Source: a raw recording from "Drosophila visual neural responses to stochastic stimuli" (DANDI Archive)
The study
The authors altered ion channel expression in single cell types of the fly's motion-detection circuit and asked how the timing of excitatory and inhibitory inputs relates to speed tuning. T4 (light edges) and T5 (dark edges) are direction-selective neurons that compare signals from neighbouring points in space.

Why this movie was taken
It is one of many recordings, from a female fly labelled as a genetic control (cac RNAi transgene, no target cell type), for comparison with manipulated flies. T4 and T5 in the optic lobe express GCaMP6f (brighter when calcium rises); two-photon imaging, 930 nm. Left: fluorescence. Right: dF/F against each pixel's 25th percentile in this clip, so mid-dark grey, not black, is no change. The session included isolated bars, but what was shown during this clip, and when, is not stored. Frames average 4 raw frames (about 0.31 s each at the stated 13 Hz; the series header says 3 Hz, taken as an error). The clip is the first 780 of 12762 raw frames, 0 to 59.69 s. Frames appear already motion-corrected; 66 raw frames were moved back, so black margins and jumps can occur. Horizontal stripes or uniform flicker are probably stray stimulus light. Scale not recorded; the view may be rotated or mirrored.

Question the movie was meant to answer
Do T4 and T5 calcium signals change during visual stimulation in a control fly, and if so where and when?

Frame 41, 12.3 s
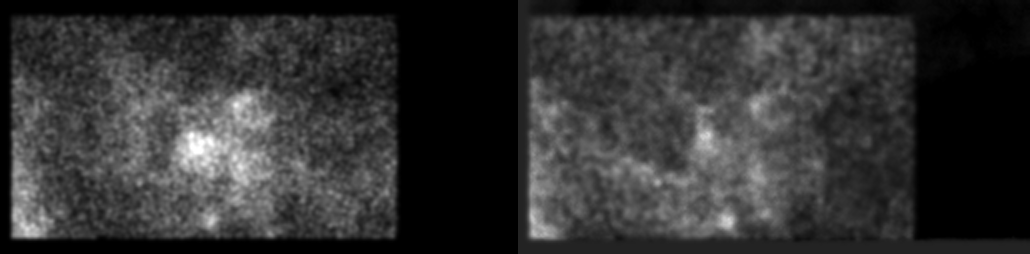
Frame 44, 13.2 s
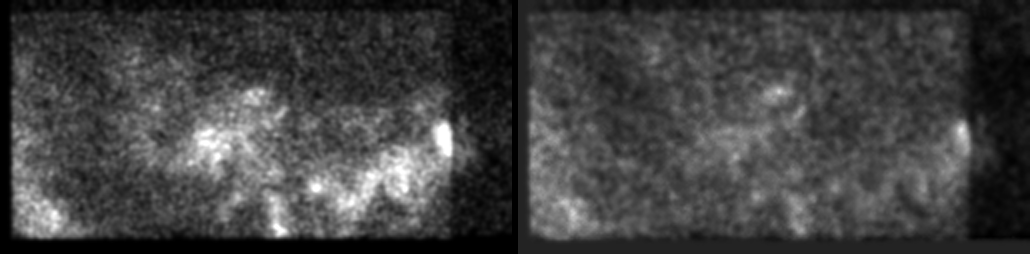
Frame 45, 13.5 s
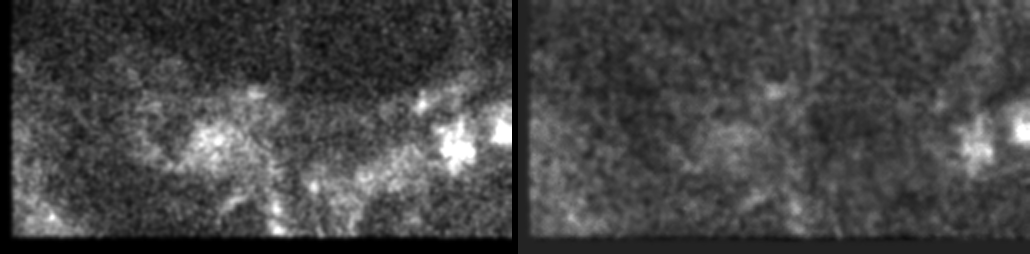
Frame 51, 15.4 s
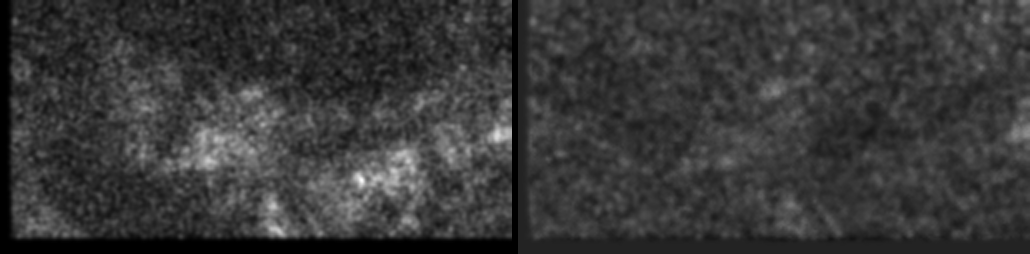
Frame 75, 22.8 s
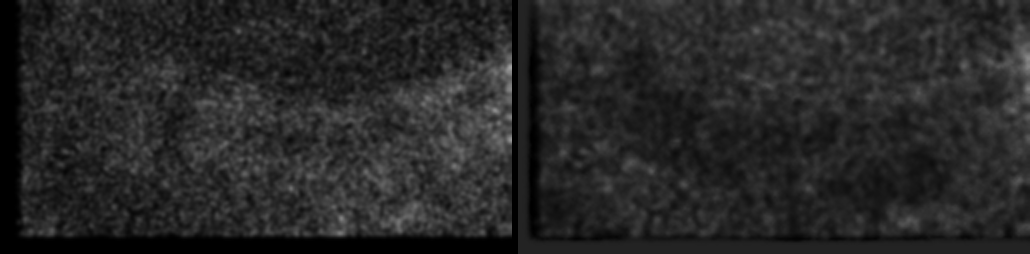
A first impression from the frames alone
The stratum used follows wave direction rather than contrast. Seen: both far-to-near waves (33.8-34.2 and 46.5-47.4 s) are concentrated in the border strip, while the near-to-far waves favour the deeper strip (13.5 and 25.2 s). Each direction includes one probable light and one probable dark edge, so contrast alone does not explain the split. Established: T4 and T5 axons with the same preferred direction share a lobula plate layer. Inference: the strips may be two direction layers. A caveat is that the border strip also reached about 190% dF/F at 25.5 s, in a near-to-far wave, so separation is incomplete.

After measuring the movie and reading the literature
Opposite motion directions light up different layers
In this fly and four of five others, calcium waves sweeping one way shift activity toward the edge strip of motion-sensing tissue and waves sweeping the other way shift it toward a deeper strip, for both brightening and darkening, as expected if the strips are known layers tuned to opposite directions.

What could not be tested comes first. Both near-to-far waves precede both far-to-near waves, here and in the other movies, so direction is confounded with order; only the first 60 s is available, and there is no stimulus log or layer marker. Wave 2 does not fit the reader's statement.

T4 and T5 report moving light and dark edges, and terminals with one preferred direction share a lobula plate layer (stated in PMC5582866). The question is whether the two strips behave like such layers.

The waves are real: four diagonal tracks in flattened kymographs, with the dominant strip rising roughly 5- to 12-fold above the largest quiet-window value. With fixed strips, the border-minus-deep index for two stretches of the arm is -0.62, -0.47 in wave 1; -0.16, +0.12 in wave 2; +0.52, +0.77 in wave 3; and +0.42, +0.40 in wave 4. The expected strip dominates in 3 of 4 waves; wave 2 is mixed.

Background light indicates one light and one dark edge per direction. Light waves of opposite direction have opposed maps (r = -0.68), and strips defined from light waves predict dark ones (rho 0.61), so contrast alone does not set the strip.

With the arm halved by depth, blind to direction, the shift appears for both contrasts in 5 of 6 flies, including this one; 15982695 fails. The stricter map test passes in 3 of 6, is positive but not significant in 2, and is negative in 1. In 15983074 the two dark maps resemble each other (r = 0.67).

Could processing have made this? Averaging four frames blurs wave timing but cannot swap strips, and mean or peak measures agree. Strip offsets of up to 6 px keep the signs, though wave 4 nearly vanishes at one extreme. Margins hide part of the far end. Tissue displacement is not excluded by design, but quiet strip balance moves the wrong way before wave 3, and measured in-plane shifts are far smaller than the strip separation.

I conclude, at about 0.85, that the strips are layers of opposite preferred direction. Seen: the shift of strip balance with direction. Inferred: layer identity, edge stimuli and screen direction. The principle is old: PMC7069908 reviews it for both T4 and T5, and PMC5047565 images it. The source paper could not be opened. Nothing new in principle remains. A dark-edge spill in the first direction (5 of 6 flies) is not matched in the second (2 of 6) and is not a general finding.

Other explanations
1. Axial displacement or time order (about 0.08). Not excluded by design: both near-to-far waves come before both far-to-near waves in every movie, so repetition across flies does not separate order from direction. Against displacement: quiet strip2/strip1 balance in this fly is 0.83 before wave 2, 0.58 before wave 3, 0.87 later, so it moves the wrong way before wave 3; wave ratios reach 1.63 against a quiet range of 0.52-1.06; quiet ratio correlates 0.15 with vertical shift; measured in-plane shifts are at most 7 half-resolution px against a strip separation of about 26. For: structural correlation between the quiet images before waves 2 and 3 is only 0.62 (0.40-0.68 in four others), when luminance also changed.
2. Contrast alone sets the strip (about 0.02): waves 1 and 3 are both light and use opposite strips (map r -0.68). As a modifier it is seen: wave 2 less deep than wave 1.
3. The strips are different compartments (for example dendrites) rather than two terminal layers (about 0.04): not tested, no stack.
4. Noise or stray light (about 0.01): the dominant strip of each wave exceeds the largest quiet-window rise roughly 5- to 12-fold. The weak strip in wave 1 is close to the quiet maximum (79 against 48).

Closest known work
PMC7069908 (opened by passages), nearest: reviews Maisak et al. 2013, a different direction encoded in each lobula plate layer, identical results for T4 and T5 lines. Same principle; gratings, not a sweeping edge. Nothing in principle is left as new; what remains is its appearance as travelling waves in these raw recordings.
PMC5582866 (opened by passages): states the layer-direction map; apparent motion stimuli.
PMC5047565 (opened by passages): images direction-specific sublayers of T4/T5 terminals; gratings, diagonal motion.
PMC13211874 (opened by passages): ON and OFF edges in four directions, terminals assigned to layers A-D; closest method.
PMC3830704 (Maisak et al. by recall): could not be opened.

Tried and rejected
Whole-field map correlations mixed neuropils; in 15983074 the two dark waves correlated most (0.68), against the direction reading, and in 15982695 the light-dark same-direction value was -0.08. Restricting to the arm left these at 0.67 and -0.22. Template registration was unreliable in dim frames and used only as a covariate.
Strips chosen on light waves make light-wave separation circular, so direction-blind halves and dark-defined strips were added. With dark-defined strips, the light shift is in the expected sense in 5 of 6 flies (second-strip share for light: 0.31 to 0.76, 0.40 to 0.51, 0.22 to 0.58, 0.38 to 0.56, 0.34 to 0.61; 15982695 0.49 to 0.37).
Wave direction was not clean in every strip of other flies: for example wave 3 r = 0.09 in 15982397 strip 2, -0.32 in 15982654 strip 2, and +0.55 in 15982695 strip 2. The p values in a check come from shifted maps that wrap at the edges and are approximate.

